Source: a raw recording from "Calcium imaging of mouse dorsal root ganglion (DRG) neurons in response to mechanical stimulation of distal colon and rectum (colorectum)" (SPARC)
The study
The authors image DRGs still connected to the colorectum ex vivo, apply mechanical stimuli (distension, mucosal shear) and then chemicals, and ask which sensory neurons respond and in which ganglia they lie.

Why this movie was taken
It is one of many recordings, made to survey colorectal afferents across spinal levels, and was not chosen for what it shows. It films the L1 DRG of a male mouse, 9.4 weeks, saline group. VGLUT2 sensory neurons express GCaMP6f (brighter when calcium rises); widefield. The stimulus, read from the file name, is fluid flow along the colorectal lining; onset times are not recorded. Only a small share of a ganglion's neurons serve the colon. Top: fluorescence, reduced in size. Bottom: the same field aligned, showing each spot's rise over baseline relative to its surroundings (black none, white 5%), lightly smoothed in space and time; it hides field-wide changes, and movement, focus shifts, debris or dust can light it up. 175 frames, 0 to 34.8 s, one in 20 of 3500 kept, so brief events can be missed. Scale unknown; the record's pixel size and frame rate do not fit this file.

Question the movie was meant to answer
Do any neurons in this ganglion change calcium during the recording, and if so which, when and for how long?

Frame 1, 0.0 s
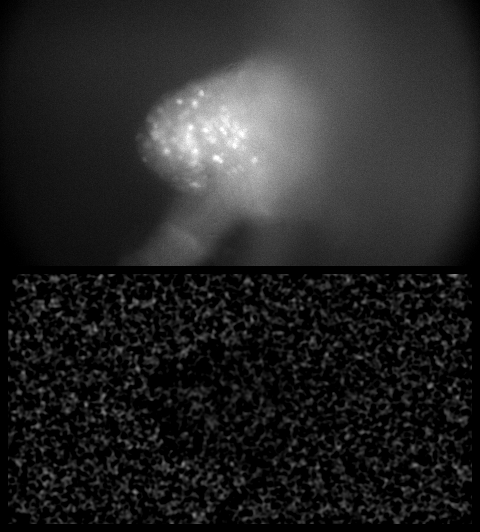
The L1 ganglion houses the cell bodies of sensory neurons whose single axon splits, one branch running to the periphery and the other to the spinal cord. The few that serve the colon probably reach it through the lumbar splanchnic nerves. In work on other colorectal afferents, flow along the lining deforms mucosal endings and opens mechanically gated channels; if the endings fire, spikes travel toward the cord and can invade the soma, where voltage-gated calcium channels open and GCaMP6f brightens. A soma that lights up therefore reports spikes arriving from a distant ending, and the experiment asks whether any cell here does so.

At this moment the ganglion appears quiet. Several dozen somata glow at one end of the ganglion, while the rest is a diffuse haze, probably from neurons out of focus or deeper in the tissue, and a nerve or root trunk leaves below. Steady brightness reflects how much indicator a cell holds, its resting calcium and its depth, so the brightest cells need not be active. No soma stands out in the rise-over-baseline map: the ganglion shows only weak speckle, fainter than in the cell-free surroundings, as expected where more light makes noise proportionally smaller. Whether flow has begun cannot be told.

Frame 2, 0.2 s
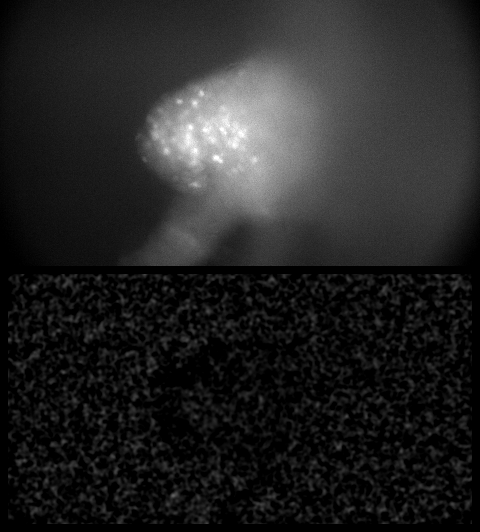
The ganglion stays quiet over these 0.2 s: the same somata glow in the same places, and none brightens in the rise-over-baseline map by more than the flicker around it. The speckle fades across the whole field, cell-free regions included, so it does not report falling calcium and probably comes from the time-smoothing having fewer frames to average at the very start.

The interval is short but not uninformative. In other neurons GCaMP6f brightens within tens to about a hundred milliseconds of a spike burst and takes several hundred to fade, so a strong burst reaching an in-focus soma should have begun to show. One or two spikes might not, because they can admit too little calcium to rise above this noise, and neurons deep in the haze could fire unseen. The silence fits flow not having started, or no visible cell responding to it.

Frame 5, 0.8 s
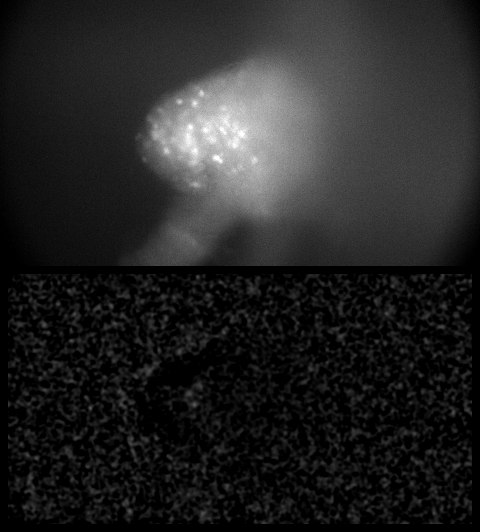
A small group of somata among the brightest cells near the ganglion's tip may be starting to gain calcium, but the evidence is weak. Two or three faint spots emerge there on the rise-over-baseline map from about 0.4 s and strengthen through 0.8 s, reaching roughly 1.3-1.5%; one of the strongest lies a little toward the nerve trunk. They stay in place while the speckle around them changes, so they are more than single-frame noise, though only slightly brighter than it.

If spikes have reached these cells, the slow, shallow climb would fit sparse firing, or light blurred from an active neuron at another depth, better than a strong burst, which usually drives GCaMP6f up abruptly. Tissue movement is at least as likely: over the same interval a dark band deepens inside the ganglion's upper margin while a faint bright rim forms just outside it, as a slight shift or focus change would produce. A genuine transient should peak and decay in individual somata independently of that rim. For now, no response can be claimed.

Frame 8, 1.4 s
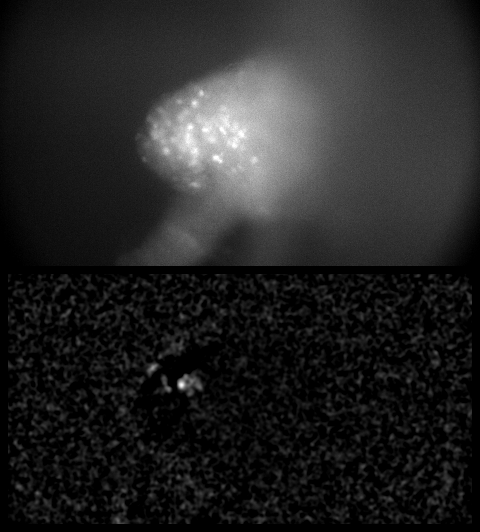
The ganglion is probably tilting or slipping out of focus, and the one soma-sized spot that brightens near its tip looks like part of that movement. The spot, beside the earlier faint group, climbs from barely visible at 1.0 s to roughly 4-5% at 1.4 s. Alone, such a local climb over a few tenths of a second would fit a spike train invading one cell body and opening its voltage-gated calcium channels, with GCaMP6f summing the entry.

It is not alone. A bright soma just inside the upper margin dims by about 12% over the same 0.4 s and blurs in the fluorescence, which makes the dark band there. The rim patch and streaks nearer the tip strengthen, and the nerve trunk begins to slide. Spikes in one neuron should not darken another cell body or move a nerve. A focus change would do both, sharpening a faint deeper soma while blurring a shallower one. The trunk-side spot among the earlier faint group has sunk back toward the speckle, so its case as a separate responder weakens.

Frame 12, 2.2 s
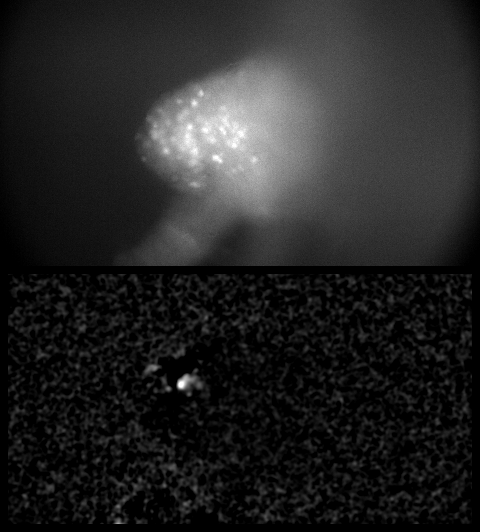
The ganglion is now held in a shifted position, and the signal near its tip holds with it, so movement explains it better than calcium. The tip signal reaches the map's 5% ceiling by about 1.8-2.0 s; in the fluorescence it levels off near 6.5% above its surroundings. The bright soma inside the upper margin is dimmed by 12-13% over the same time, and the nerve trunk has slid by roughly a seventh of a soma's width. All three changed together and now plateau together.

A rise lasting more than a second could also come from repeated spikes, each adding calcium faster than pumps and mitochondria remove it, but that would leave the darkened neighbour and displaced trunk unexplained. In the fluorescence the brightened spot is a faint, elongated group of cell bodies that has become sharper while the shallower soma blurs. The rim patch weakens slightly after 1.6 s while the tip signal stays flat, so the tissue does not move as one rigid piece. The bright edge and dark patch over the nerve trunk fit its sliding.

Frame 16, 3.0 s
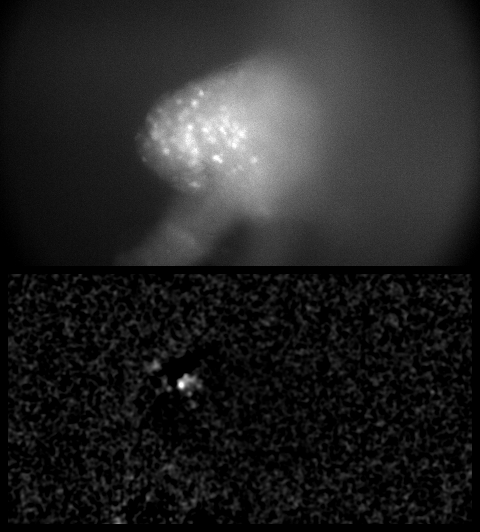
The ganglion stays in its shifted position, and no calcium is visibly being cleared from the soma near its tip. The signal stays at the map's ceiling through 3.0 s and, in the fluorescence, is flat at about 6-6.5% above its surroundings; the saturated area shrinks a little, but the core does not fall. The soma inside the upper margin remains dimmed by about 12%, and the nerve trunk remains displaced.

A cell firing steadily could hold such a level if calcium entry matched removal, but a flat top shared by a brightened cell, a darkened cell and a displaced nerve is what a tilted ganglion at rest would give. The broader signal beside the soma separates into small lumps that stay in place. These are probably neighbouring cell bodies brought nearer to focus with it. The bright edge over the nerve trunk is weaker on the map, yet the trunk has not slid back. A decay in the tip signal while the neighbour stays dark would favour calcium; joint recovery would favour movement.

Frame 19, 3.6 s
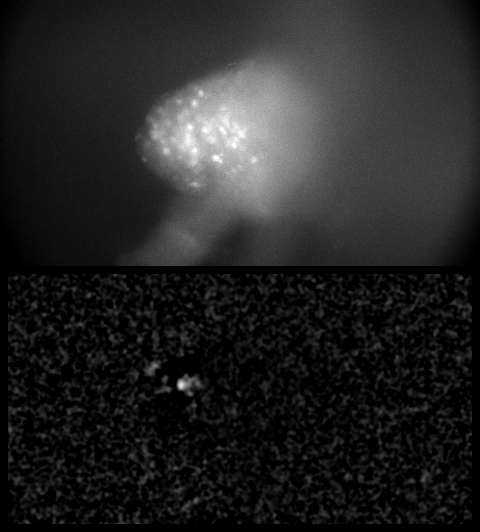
The ganglion starts to swing back, and the soma near its tip loses signal as it does. The signal holds until 3.4 s, then falls in a single step from about 6.5% to about 4% above its surroundings at 3.6 s, dropping just below the map's ceiling. In the same step the dimmed soma inside the upper margin begins to recover and the nerve trunk slides more than halfway back.

For a calcium signal, this would be the start of decay after spikes slow or stop. The timing argues otherwise: a pump-driven fall in one neuron has no reason to begin when another cell body brightens and the nerve returns. The rim patch fades little so far, so the margin may be settling later than the cells beneath it. The broader signal beside the soma dims modestly without a time course of its own, so no second responder can be claimed.

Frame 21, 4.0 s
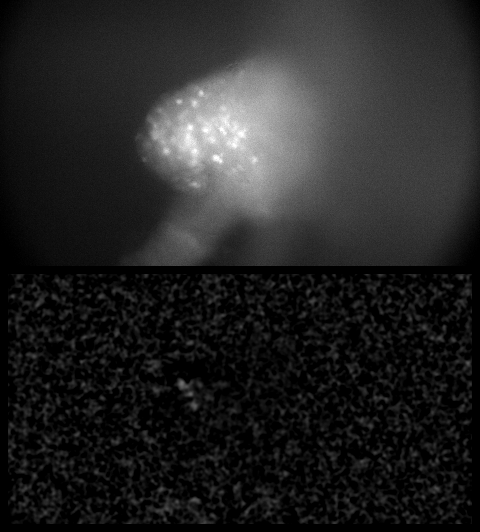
The ganglion settles back, and the tip signal collapses with it, which points to movement and not to a neuron clearing calcium. Between 3.6 and 4.0 s the core falls from about 4% to roughly 2%. A soma whose spikes had stopped could do this, because GCaMP6f commonly halves within a few hundred milliseconds.

The decay is not private to this cell, however. The dimmed soma inside the upper margin regains its full brightness over the same 0.4 s, the nerve trunk returns to its starting place, and the rim patch, the streaks nearer the tip and the broader signal beside the soma all fade. Calcium leaving one cell should not restore another that had gone dark. A small spot just beyond the soma, toward the nerve trunk, strengthens to about 1.6%. It occupies the same place as one of the faint spots at 0.8 s, and is too weak to call a responder.

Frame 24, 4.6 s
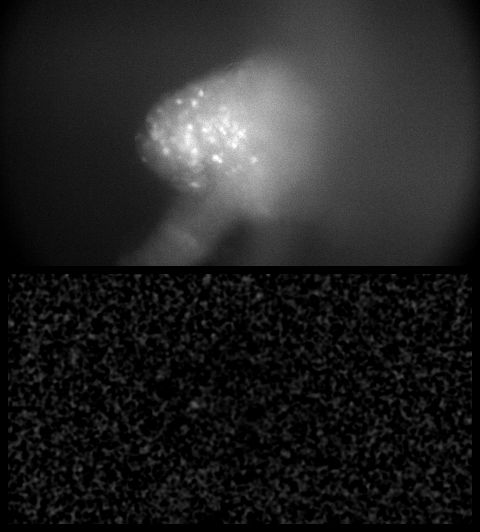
The ganglion has almost returned to baseline, and the way it did so points to tissue movement and not to a neuron clearing calcium. The signal at the tip soma does not simply dim in place: between 4.0 and 4.4 s its brightest point shifts by about a spot's width, away from the nerve trunk. At 4.4 s a second spot has appeared nearer the tip, beside a dark patch, and a very bright soma closer to the trunk dims by nearly 2%. By 4.6 s both spots have sunk to the level of the speckle.

Calcium being pumped out of a soma should leave a fading spot fixed on that cell. Bright and dark changes that appear and vanish together within a few tenths of a second are more like cells sliding or refocusing against the baseline image. With the whole 1-4 s rise mirrored by a darkened soma, little room is left for a real transient beneath it, though a small one cannot be excluded.

The small spot toward the nerve trunk, at about 1.6%, persists roughly in place after the others go. It could be sparse firing in one soma or residual misalignment, and is too weak to call a response.

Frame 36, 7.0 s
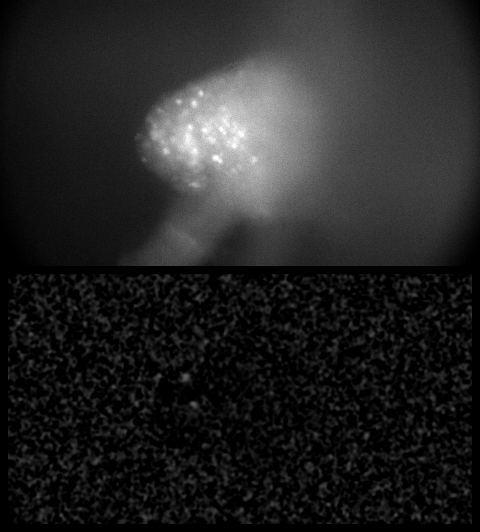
The ganglion is probably moving in repeated small jerks, with no cell clearly firing. Two spots, one nearer the tip and one deeper among the bright somata, appear together by 5.4 s. At 5.8 s the tip spot is almost gone and the other weaker; both return at 6.2-6.6 s, and by 7.0 s the tip spot is nearly lost again. Shared input could make two neurons fire together, and GCaMP6f can fall this fast. But a dark patch deepens beside the pair, and a very bright soma nearby dims by 2-3%, in step with both. Shifting or refocusing explains that better, and the paired spots and dark patch at 4.4 s look like the same effect.

The deeper spot keeps about 1.5-2% when its partner weakens, which could be a lasting offset as easily as calcium. The small spot toward the nerve trunk is steadier, wavering between about 1.2 and 2% in place since about 3-4 s while the pair flickers. Sustained low-rate firing or a lasting focus offset would both fit. It is now the better candidate, but still not a demonstrated response.

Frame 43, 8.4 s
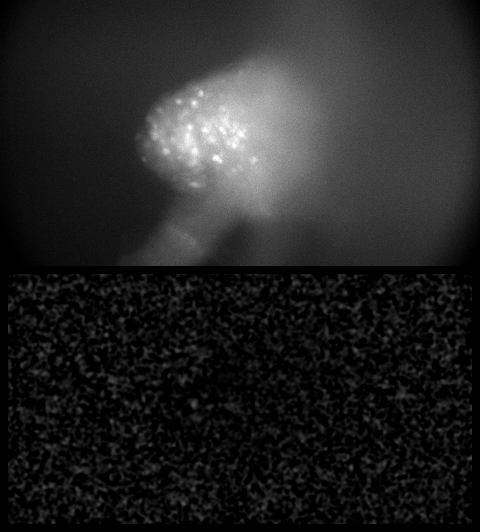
The ganglion is still displaced, and one soma toward the nerve trunk remains the only candidate for a real calcium rise. The deeper spot stretches by 7.4 s, breaks up at 7.6 s and is gone by 8.0 s, as is the dark patch beside it, which is what tissue sliding back would do. The movement has not ended, though: at 7.2-8.4 s several bright somata across the tip are each a little brighter on one side and dimmer on the other, the mark of a slight sideways shift, and the soma that dimmed with the pair recovers only gradually. The trunk-side spot stays compact and in place, is clearest around 7.4-8.0 s at nearly 2%, then dims to about 1.3% by 8.4 s.

If this is calcium, a faint rise lasting several seconds would need repeated sparse spikes, since GCaMP6f would have faded long before after a single burst. Slowly adapting mechanosensory afferents can fire this way during sustained stimulation, but flow timing is unknown here. A focus offset at one bright cell would look the same, and the continuing movement makes that harder to dismiss.

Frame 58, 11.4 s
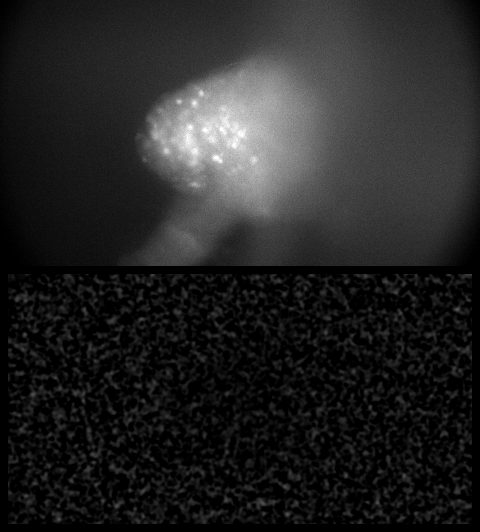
The ganglion falls quiet again as its last candidate neuron returns toward baseline. The trunk-side soma fades gradually, still faintly visible at 8.8 s but lost in the speckle by about 9.4-10 s, and does not come back by 11.4 s. Its spot stayed in place, as calcium leaving one cell should. But the sideways shift of its neighbours weakens over the same second, and the bright soma that had dimmed beside it recovers then too, so a slow return of focus would produce the same fade.

The size also counts against a strong response. In ex vivo recordings of lumbosacral ganglia with GCaMP6f, a neuron was scored as firing when its signal rose by 3% within 0.2 s (PMC6513768); this one wavered gradually below about 2%. Sparse firing for about five seconds remains possible, but the evidence is weak.

From about 10 s no soma rises above the flicker and the paired patches do not recur. The visible cells are therefore silent or firing too sparsely to detect, whether because flow is absent or because they do not serve the stimulated lining.

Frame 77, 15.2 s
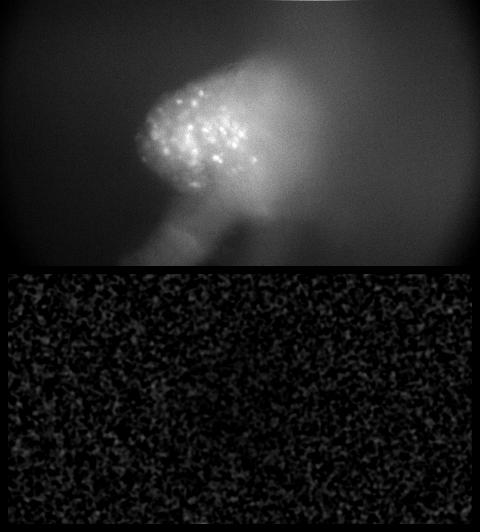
The ganglion remains quiet: no soma rises above the speckle between 11.4 and 15.2 s, and the bright cells near the tip keep their places and brightness. A faint patch among them at 14.6 s is no stronger than the flicker and has gone by 15.2 s. The paired bright and dark patches of movement do not return either, so the tissue seems to have settled.

Neither the tip soma nor the trunk-side soma has brightened again in about six seconds. That counts somewhat against regular spontaneous bursting in the trunk-side cell, but fits a single episode of firing as well as a focus offset that ended. Silence here does not mean every neuron is at rest: single spikes could stay below the noise, and steady firing throughout the recording could be absorbed into the baseline. If flow is running now, none of the visible cells shows a detectable response.

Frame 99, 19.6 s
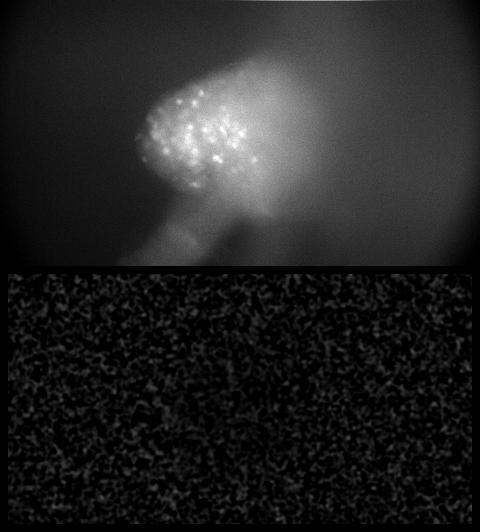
The ganglion stays quiet from 15.2 to 19.6 s. No soma holds a rise above the flicker, the bright cells near the tip keep their places, and the paired patches of movement do not return, so calcium in the visible neurons is steady within what this map can detect.

The quiet has now lasted about ten seconds, and every candidate rise so far fell within roughly the first nine, when the tissue was also moving. That coincidence weakens the case for the trunk-side soma, because a focus offset would naturally end once the tissue settled. There is another possibility, though only a guess: flow starting early could have both tugged the attached ganglion and briefly excited endings that then adapted. Without onset times the two cannot be told apart. A rise in a single soma while the tissue is this still would be much stronger evidence of firing.

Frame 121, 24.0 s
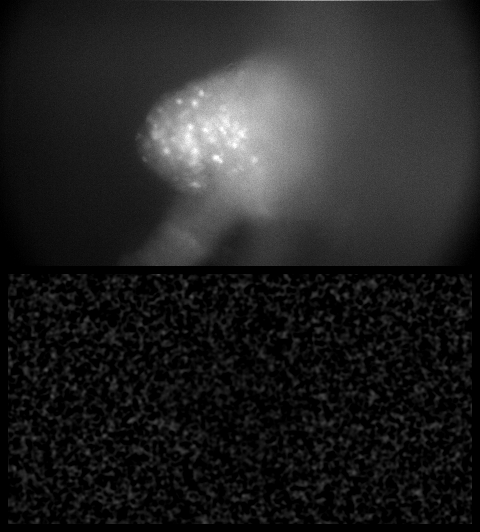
The ganglion remains quiet from 19.6 to 24.0 s: the bright somata keep their places and brightness, none holds a rise above the speckle, and the paired patches of movement do not return. Visible neurons are therefore holding calcium steady within what the map can detect, and neither the tip soma nor the trunk-side soma has a second episode after some fifteen quiet seconds.

Such silence would not be surprising even if flow were running. In electrophysiological work on mouse colon, the splanchnic supply, which includes L1, carries few mucosal afferents and many serosal and mesenteric ones, which fine stroking of the lining excites poorly; mucosal endings are commoner in the pelvic supply from lumbosacral ganglia. A gentle shear might thus recruit few or no cells here. That remains inference, since this recording shows neither flow timing nor which somata serve the colon.

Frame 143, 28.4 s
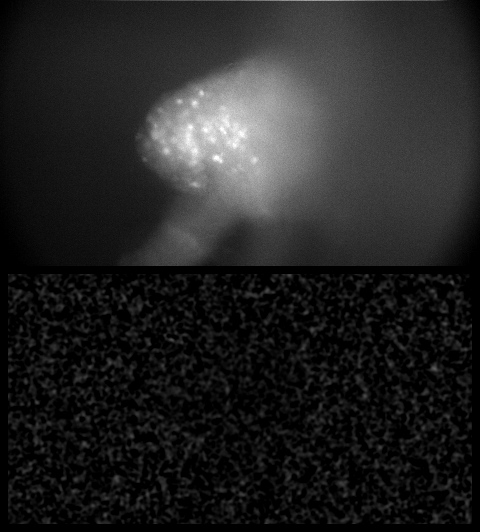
The ganglion stays quiet from 24.0 to 28.4 s. The bright somata near the tip keep their places and brightness, none holds a rise above the speckle, and neither earlier candidate returns. The strongest speck at 28.4 s lies well outside the ganglion's bright somata, where no cell body is visible, so it probably marks how bright chance flicker can get.

Nearly twenty seconds of silence is what resting sensory neurons would be expected to show. Their somata receive almost no synaptic input, and mouse colonic mucosal afferents are generally silent unless their endings are touched (PMC6288476). Silent somata need not mean silent endings, though. The soma hangs on a side branch of the axon, and a spike can pass on to the cord without it. The failures described at this branch point in other work mostly concern onward conduction to the cord at rates above 5-10 Hz (PMC4686302), so they would not obviously hide slow firing. Isolated spikes are more likely to be missed because each adds little calcium to a soma that is dim, deep or out of focus.

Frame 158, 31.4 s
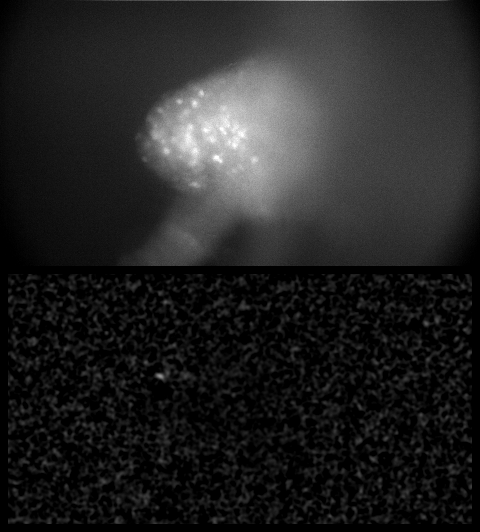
The long quiet ends with another small jerk of the ganglion: a compact spot rises near its tip, in the same place as the tip member of the pair that flickered at 5.4-6.8 s. The spot is absent at 30.8 s and stands at roughly 3% by 31.4 s, clearly above the speckle. A spike burst invading one soma could do this, because GCaMP6f brightens within a few hundred milliseconds once voltage-gated calcium channels open.

The neighbouring cells are not flat, however. A dark patch lies directly beside the spot, one bright soma near the upper margin dims by about 2% from 31.0 s, and the very bright soma that dimmed with the earlier pair dims again by about 1%, while the pair's deeper member brightens faintly. Calcium entering one neuron should not dim several others, although measuring each spot against its surroundings can darken the edge of a bright one. A slight slide or refocus of the tissue explains the whole set more simply. A smooth decay fixed on that soma would favour firing; joint recovery would favour movement.

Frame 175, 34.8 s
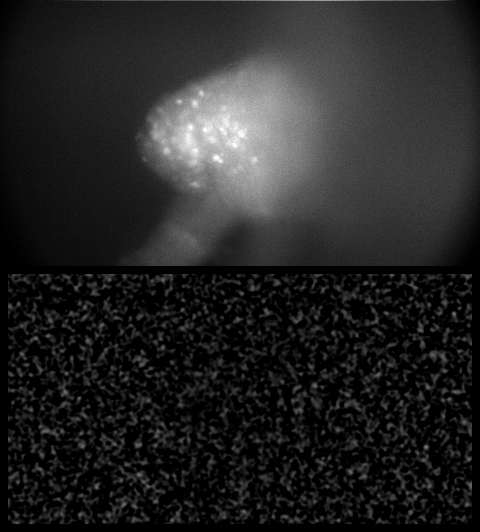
The ganglion ends the recording at baseline, with no neuron shown convincingly to have fired. Before the tip spot fades, the deeper member of the earlier pair strengthens beside it, to about 1.5% at 31.8 s; both spots have sunk into the speckle by 32.0 s, and the somata that had dimmed recover at about the same time. The same two places lighting together again, with the same neighbour darkening, favours a brief shift or refocus of the tissue. A short burst is not excluded, because GCaMP6f could lose a 3% rise in 0.6 s, but it would not readily explain the dark neighbours.

From then to 34.8 s the bright somata keep their places and none holds a rise above the speckle. The stronger speckle at the very end covers the cell-free field too, so it probably reflects time-smoothing with fewer frames, not calcium.

Over the whole movie, the trunk-side soma's faint rise, clearest from about 4 to 9 s, is the only candidate left, and a weak one, since the tissue was shifting throughout it. The flow may have driven no visible L1 cell, or only sparse firing too weak to detect; without onset times, nothing can be tied to the stimulus.

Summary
DRG somata are relays: when a colorectal ending fires, spikes heading for the cord can invade the soma, open voltage-gated calcium channels and brighten GCaMP6f. Here several dozen L1 somata are in view, and most stay at baseline throughout.

The changes cluster in the first nine seconds. A soma-sized signal near the ganglion's tip climbs from about 1 s, passes the map's 5% ceiling by about 2 s (about 6.5% above its surroundings in the fluorescence), stays flat to 3.4 s and collapses by 4.6 s. Over the same seconds a bright soma near the upper margin dims by about 12% and recovers, and the nerve trunk slides by about a seventh of a soma's width and returns. The tissue therefore tilted or refocused. Paired bright spots with dark neighbours flicker at 4.4 s and from 5.2 to 7.4 s, also movement. A trunk-side soma's spot, faint at 0.8 s, wavers between about 1.2 and 2% from 3-4 s and fades by 9.4-10 s.

The ganglion is then quiet for about twenty seconds. At 31.4-31.8 s the same pair lights up again, with neighbouring somata dimming, and is gone by 32.0 s. The recording ends at baseline.

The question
No neuron is shown convincingly to change its calcium. The strong tip signal (about 1-4.6 s, above the ceiling at 2.2 s) is very probably movement, because a darkened neighbour mirrors it almost exactly. The only remaining candidate is the trunk-side soma (clearest about 4-9 s, below about 2%, visible at 7.0 s). It stays in place, but its neighbours were sliding and dimming through the same period, so a focus offset would look the same. The frames at 19.6 and 34.8 s show no detectable response. For comparison, in another shear recording of an L1 ganglion from this mouse one soma rises about 3% more than once, fixed in place and with no comparably dark partner; nothing here looks like that. Brief or single-spike firing, deep cells and steady firing could all be missed. Without onset times, nothing can be tied to flow.

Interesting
1. The trunk-side soma's rise lasts about five seconds. It could mean sustained low-rate firing, but mouse mucosal afferents answer light stroking with a brief burst (PMC6288476), so a shear response would more likely be short. Confidence that it is calcium is low. Its raw trace at full frame rate, repeated timed flow and a calcium-insensitive reference label would test this.

2. Movement can imitate a response. The tip signal jumps by more than 3% within 0.2 s, enough to meet the scoring rule used in related ganglion recordings (PMC6513768), yet a neighbour darkens in step. The flickering pair also lights up repeatedly in a recording of this same field during probable distension, again with dark patches, so these cells probably sit where the tissue shifts easily. That the tissue moves is well supported; whether flow, a colonic contraction or something else tugs it is a guess. Filming the colon and ganglion together, with synchronised flow and a muscle relaxant, would test it.

3. Dozens of visible somata stay silent for about twenty seconds. Mucosal afferents make up only about 4% of mechanosensitive splanchnic afferents in mouse, against 25% of pelvic ones (PMC6288476), so gentle shear may reach few L1 cells. The silence is fairly secure for large, in-focus transients; its cause is unknown. Retrograde labelling from the colon, distension of the same ganglion, and nerve recording during imaging would separate few endings from missed spikes.

